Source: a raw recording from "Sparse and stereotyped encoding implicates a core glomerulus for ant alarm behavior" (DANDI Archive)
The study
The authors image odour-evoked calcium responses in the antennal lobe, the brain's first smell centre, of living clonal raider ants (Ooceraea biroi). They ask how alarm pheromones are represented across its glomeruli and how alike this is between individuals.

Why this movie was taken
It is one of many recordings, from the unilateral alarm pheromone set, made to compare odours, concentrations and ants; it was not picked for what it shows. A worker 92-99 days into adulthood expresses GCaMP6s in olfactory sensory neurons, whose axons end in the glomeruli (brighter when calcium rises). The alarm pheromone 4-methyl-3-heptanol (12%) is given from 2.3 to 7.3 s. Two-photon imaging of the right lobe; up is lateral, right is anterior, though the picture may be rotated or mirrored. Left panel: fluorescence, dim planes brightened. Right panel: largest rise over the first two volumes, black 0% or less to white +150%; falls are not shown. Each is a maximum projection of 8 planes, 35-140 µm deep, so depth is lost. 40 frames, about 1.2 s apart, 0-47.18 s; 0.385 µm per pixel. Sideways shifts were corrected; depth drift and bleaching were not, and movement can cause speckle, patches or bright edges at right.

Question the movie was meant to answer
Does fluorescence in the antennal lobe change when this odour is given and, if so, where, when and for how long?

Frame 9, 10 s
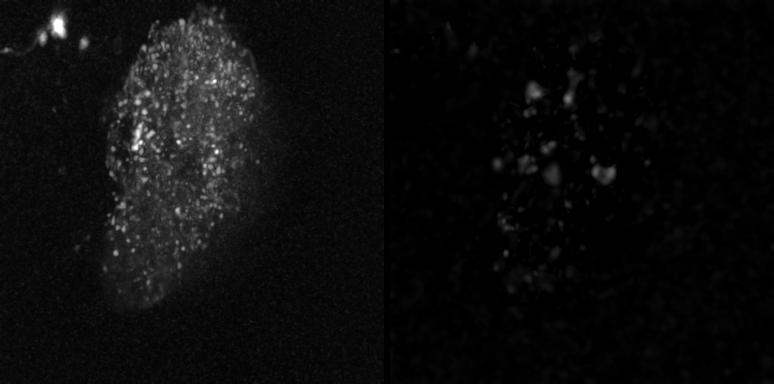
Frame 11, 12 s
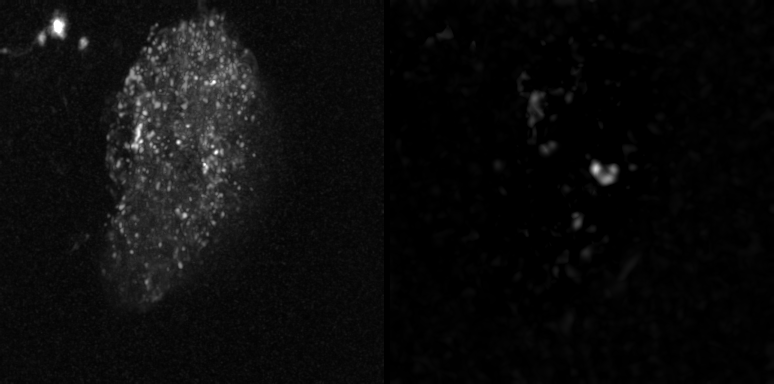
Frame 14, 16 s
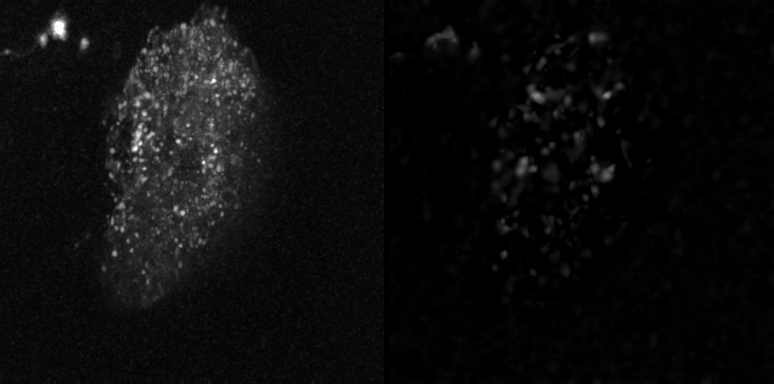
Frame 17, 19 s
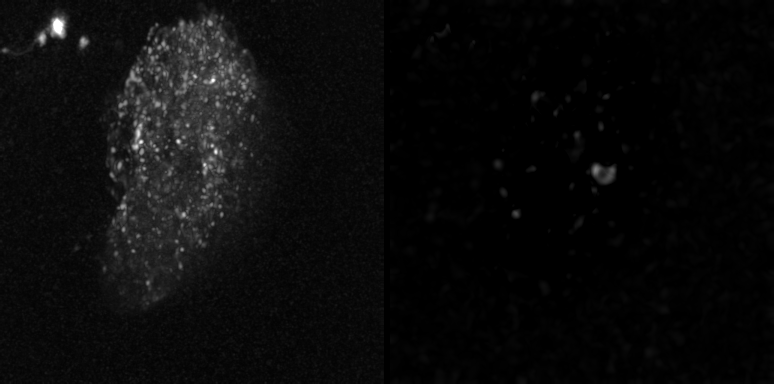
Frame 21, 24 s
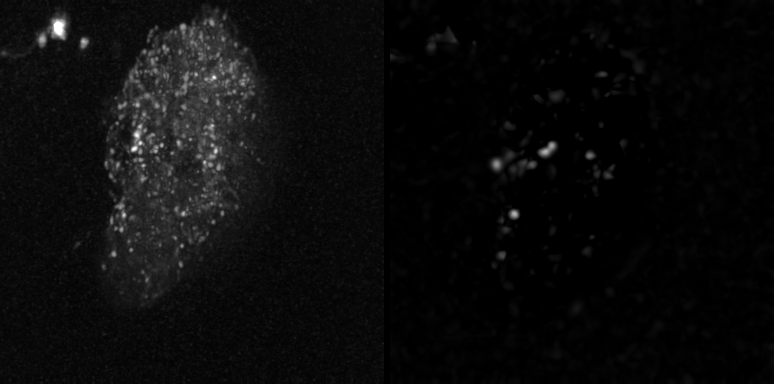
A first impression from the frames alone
A confined glomerular input rises after the odour ends and stays raised for about 15 s. Seen: the cup is absent through 7 s, clear at 8 s, brightest at 12 s, and stands almost alone in the quiet volumes at 19-22 s before breaking up by 24 s. Notes: another same-odour recording of this ant shows the same place, shape and delay, and one recording with a different alarm pheromone does not. Sensory terminals usually rise within about a second of odour arrival, so a start near offset plus a long plateau is unusual for the lobe's input layer. Inference: late receptor firing, release from presynaptic inhibition, slow odour clearance or a slowly arriving contaminant could each produce it. A delayed response to an alarm cue could lengthen the signal beyond the pulse.

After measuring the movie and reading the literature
Real late odour response, probably ordinary timing
In two recordings of one ant, the same spot in the smell centre lights up just after the marked end of an alarm-odour pulse and stays lit for about 15 to 23 seconds, but this falls inside the time window in which the laboratory normally expects responses, so nothing shows that it is triggered by the odour ending.

What could not be tested comes first: no movie varies pulse length, none is a solvent trial, and there is no odour trace. Nothing here can say whether the response follows odour onset or offset.

The observation itself is right. A small cup-shaped patch on the anterior side is silent through frame 7, brightens from 8.5 s, peaks at 12.1 s and stays up until about 23 s. The surrounding ring does not change, raw fluorescence rises too, and the lobe's texture still matches baseline during onset and the late plateau. The dip in between and the abrupt loss at 24 s coincide with displacement. The right panel is a largest-of-planes projection against only two baseline volumes, which can create speckle and apparent early steps; it could shape the decay, but it is unlikely to produce the same confined cup in two trials. It repeats in 2 of 2 same-odour trials of this ant, and was not seen at that position with 6-methyl-5-hepten-2-one in one trial.

The interpretation is only partly supported. A follow-up paper from the same group uses frames 1-5 as a pre-response baseline and frames 9-14 as peak. The cup peaks at frames 11 and 12, inside that window, so being after the marked pulse is not in itself unusual. Hand-picked sites in other ants and odours rise at a similar time and last 13-39 s.

However, an unbiased search goes partly against a uniform delay. Of 44 filtered compact sites in six movies, 17 start at frames 3-5, 5 at frames 6-7, 7 at frames 8-9 (3 belonging to the cup), 8 at frames 10-14 and 7 later. At least one site starts at frames 6-9 in 5 of 5 other movies, but at frames 8-9 in only 3 of 5. Two of my hand-picked comparisons fared badly: one failed the motion filter and one was dated to frame 14. In trial two a strong site starts at frame 6 and the cup at frame 9. So odour had probably arrived before the cup responded, and a slower glomerulus is a serious rival.

I put an ordinary response with the set-up's normal lag at 60%, a slower glomerulus at 30%, and an offset response at 5%. Delayed and offset motifs are known in locust receptor neurons. The nearest paper is PMC11265976; what is left as new is a three-frame lag of one site in one ant. The source paper could not be read, and identity with its alcohol-responsive glomerulus PG_a is a guess.

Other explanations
1) A slower input glomerulus (low affinity, slow build-up to threshold, slow receptor): about 30%. For: the cup (f9) follows a strong f6 site in trial two of the same ant, and starts late in 2 of 2 trials. Against: those are different glomeruli in one ant, and the fast site's identity as odour response lacks a blank control. 2) True OFF response or release from presynaptic inhibition: about 5%. Main-movie left-panel cup fluorescence dips from 83 to 72.5 before onset, which is for it; but the ring also falls (62 to 56) and trial two shows no dip (56 to 58). Pulse length was never varied. 3) Contaminant, air-switch or solvent response: about 4%; absent with heptenone, but no blank exists to exclude it. 4) Motion or projection artefact: about 1% for onset, higher for the shape of the decay.

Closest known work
Nearest: PMC11265976 (opened): same species, indicator and 40-frame 5 s protocol; few glomeruli respond to alarm pheromones; baseline frames 1-5, peak frames 9-14, area frames 6-40. Differs: 20- and 60-day ants at 3% and 48%; I found no passage on an after-odour onset. Left as new: only that one site, in one 92-99-day ant, starts 3 frames after a faster site in the same trial. PMC9925048 (opened, passages): locust receptor neurons have delayed and offset motifs, recorded electrically with varied pulse lengths. PMC5960692 (opened, passages): odour-specific post-stimulus calcium in Drosophila receptor axons. PMC4994068 (abstract only): presynaptic GABA shaping Drosophila sensory terminals.

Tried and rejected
Depth displacement as cause of onset (rejected). Heptenone late site as the same glomerulus (rejected: about 35 px, 13 um, from the registered cup position). Early f3 sites as odour-arrival markers: the main-movie f3 site does not light up in trial two, and many weak f3 sites may reflect the two-volume baseline or motion. A uniform rig latency for all sites: tested by unbiased count and not supported. Blank trials: none available.

